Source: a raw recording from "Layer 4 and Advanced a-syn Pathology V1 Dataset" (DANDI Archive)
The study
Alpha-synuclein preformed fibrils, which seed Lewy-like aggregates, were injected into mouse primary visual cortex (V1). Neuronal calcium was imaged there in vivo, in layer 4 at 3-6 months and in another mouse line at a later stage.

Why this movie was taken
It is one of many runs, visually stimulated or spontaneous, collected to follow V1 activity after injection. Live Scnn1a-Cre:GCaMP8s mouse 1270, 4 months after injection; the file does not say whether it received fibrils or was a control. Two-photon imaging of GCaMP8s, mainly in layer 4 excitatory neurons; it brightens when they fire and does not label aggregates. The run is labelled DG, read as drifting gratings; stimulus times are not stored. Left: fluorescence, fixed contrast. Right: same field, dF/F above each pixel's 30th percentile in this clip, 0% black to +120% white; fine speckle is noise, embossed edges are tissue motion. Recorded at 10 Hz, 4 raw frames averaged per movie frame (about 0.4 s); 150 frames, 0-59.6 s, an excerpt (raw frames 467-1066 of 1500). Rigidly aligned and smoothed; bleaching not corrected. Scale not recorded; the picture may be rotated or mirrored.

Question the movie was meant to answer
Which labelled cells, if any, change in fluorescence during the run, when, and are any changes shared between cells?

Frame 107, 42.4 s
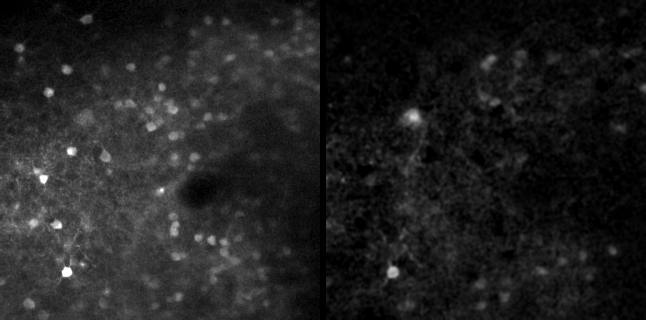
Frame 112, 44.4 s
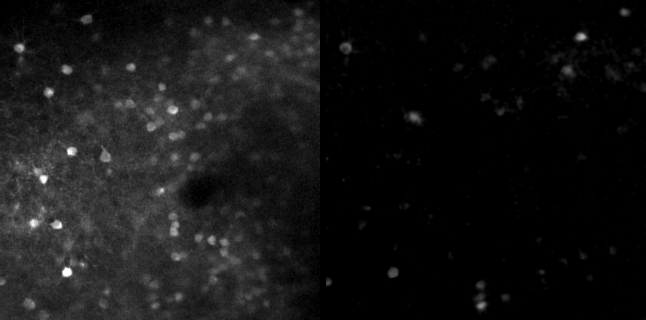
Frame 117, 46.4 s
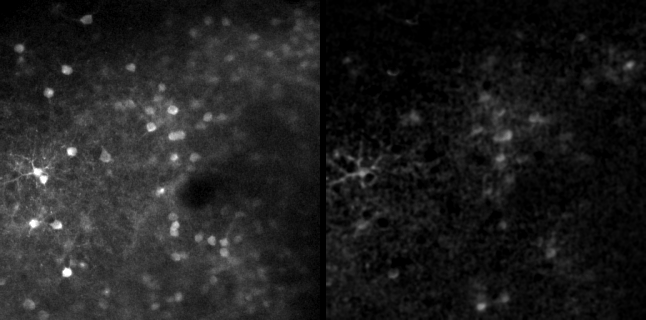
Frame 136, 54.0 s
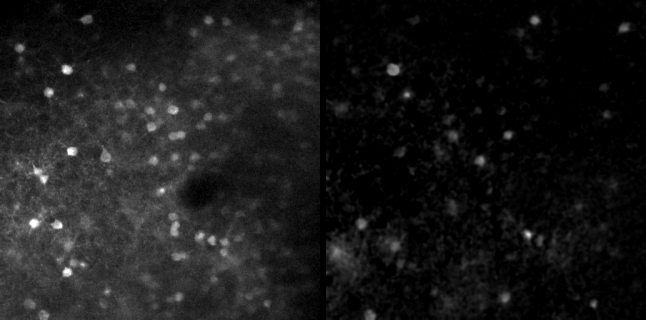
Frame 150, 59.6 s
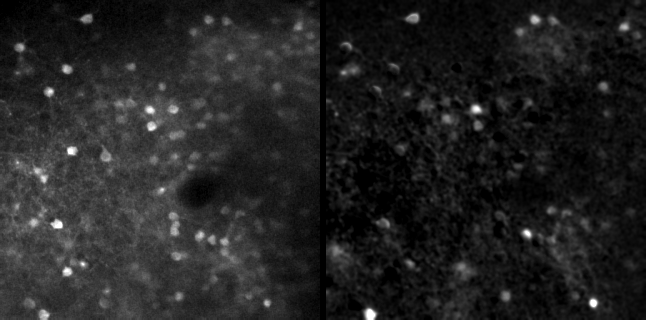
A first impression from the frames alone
A diffuse lower-left signal lasts more than 9 s through neuropil highs and lows. The notes follow this patch from 50.4 to 52.8 s, but it remains visible at 54.0, 54.4, 56.0, 57.6 and 59.6 s, outlasting at least two 4 s cycles. It follows radiating dendritic activity in the same area at 48.8-49.2 s. Most neuropil here fluctuates within seconds. Continued firing of an out-of-plane neuron is the simplest reading; prolonged local input, a dendritic plateau or a slow calcium disturbance are possible. A focus shift bringing bright processes into view is a serious alternative. Aggregates are unlabelled, so pathology cannot be inferred.

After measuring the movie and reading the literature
Sustained blurry glow is probably an out-of-focus neuron
One blurry patch in one film of mouse visual cortex brightens at about 48 seconds and stays bright for at least 12 seconds, most likely because a neuron just outside the imaged plane keeps firing, although a slow change of focus could not be excluded.

One blurred patch near the lower-left edge really does brighten and stay bright. Relative to the tissue around it, it starts to rise at 47.6 s, reaches its plateau by 50.8 s and is above four standard deviations in 30 of 30 frames from 48.0 s to the end. Other background rings give 29 or 30 of 30. It lasts at least 12 s, and the excerpt cuts off its end. The second patch, a blurred body with dendrites, has mostly faded by 56.8 s, so only one of the two named patches behaves as described.

The cause is inferred. Three needed tests could not be made or did not work: no adjacent plane exists, stimulus and behaviour times are missing, and a focus test on the width of 65 quiet cells failed its own positive control. What remains favours an out-of-focus neuron that keeps firing. The patch has a soma-sized core at a fixed centre and a weak halo. Its small earlier bumps match those of other cells: 44 of 232 are coupled at p<0.05 where about 12 are expected. But 20 of 232 strong partners is ordinary for a cell in this field. Lasting signals are ordinary too, with 10 other sites here and 13 in five other movies. The sensor decays far faster than 12 s, so calcium must keep entering, most simply through spikes; spiking itself is not seen.

Slow focal drift is the serious rival. Fine structure near the patch, and slightly in most of the field, differs late in the clip, and 27 of 232 cells step up at 48 s against 11 down. Against drift, quiet tissue changed no more at 48 s than at other times, the overall size of cell changes was not the largest there, and the three blurred patches rise and fall at different times. These measures are insensitive to small defocus, so drift is not excluded.

Several supports in my first version were weaker than stated: the core is no wider than some focused cells, a soma-like outline shows in one frame of eight, and without neuropil correction the patch does follow the 4 s rhythm, though it stays raised.

Averaging, alignment and baseline choice cannot create the rise. The nearest paper opened describes signals from above and below the plane, including somata, entering a two-photon image; only a single example is added. The record reports no results and no study paper was found. Pathology is untested.

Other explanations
1. Slow axial (focus) shift, about 15%, not excluded. For: fine structure falls late near A (0.925 to 0.880), in the lower-left tile (0.954 to 0.874) and in 24 of 25 tiles at least slightly; 27 of 232 cells step up at 48 s against 11 down, the most upward steps of the times sampled. Against: quiet-pixel match across 48 s is 0.965, within the 0.961-0.981 of other block pairs; mean absolute step of all cells 0.059 is not the largest (0.063 at 9.6 s); structure components fitted on frames 1-110 predict 0.073 of 0.306; A holds while B falls and C rises. Sensitivity is poor: a 1 px blur leaves the match at 0.991 and cell width undetectably changed. 
2. Prolonged local synaptic or axonal input without one parent cell, about 8%. For: halo, coupling to others. Against: soma-sized core with a fixed centre. 
3. Dendritic plateau or slow calcium disturbance without matching spiking, about 4%. No propagation seen; calcium alone cannot separate it from firing. 
4. Aggregate-linked calcium change, about 1%: untestable, injection state unknown and aggregates unlabelled. 
5. Display, percentile-baseline or averaging artefact, below 1%: the rise is in the left-panel intensities, relative to local tissue. Averaging 4 raw frames (0.4 s) can hide gaps shorter than 0.4 s but cannot make a 12 s rise; the excerpt hides its end; the 30th-percentile baseline affects only the right panel. Rigid alignment cannot correct focus, so rival 1 remains.

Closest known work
Nearest: PMC5823956 (FISSA; opened, passages only). It states that the extended axial point spread brings signals from above and below the plane, from neurites and sometimes somata, into a region. Same: proposed origin of the patch. Differs: a methods paper; no 12 s example in the passages read. Left as new: only this single example and its duration, which is not a new phenomenon. 
PMC8643497 (seeded alpha-synuclein cortex; opened, passages): larger transients, unaltered decay kinetics. Differs: striatal seeding, 9 months, GCaMP6s, isolated transients. 
PMC10060165 (jGCaMP8; opened, passages): sensor decay far below 12 s. 
PMC7318612 (z-motion artefacts, V1; opened, passages): axial shifts of several microns change small structures; supports rival 1. 
PMC6974354 (V1 layer 5 soma-dendrite coupling; abstract only): dendritic signals highly coupled to somatic ones. 
PMC4632942 (V1 astrocyte microdomains; abstract only): astrocytes, not the cells targeted here (established knowledge).

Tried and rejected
Rejected: display or baseline artefact; lateral motion, repeated frames, saturation; dependence on the choice of background ring; a plateau made of 4 s responses returning to baseline (regressed trace; unregressed minimum 0.157); both patches sharing the plateau; unusual duration. 
Withdrawn from my first version: the frame-123 soma outline as support (1 of 8 frames); the three hand-picked coupled cells as special (20 of 232 cells, within the range of random seeds); half-width as separating A from focused cells. 
Failed or inconclusive: cell-width focus test (its positive control failed); early coupling of A to (153,160) (r=0.15, 35% of shifts as high); field match with other runs of this mouse.

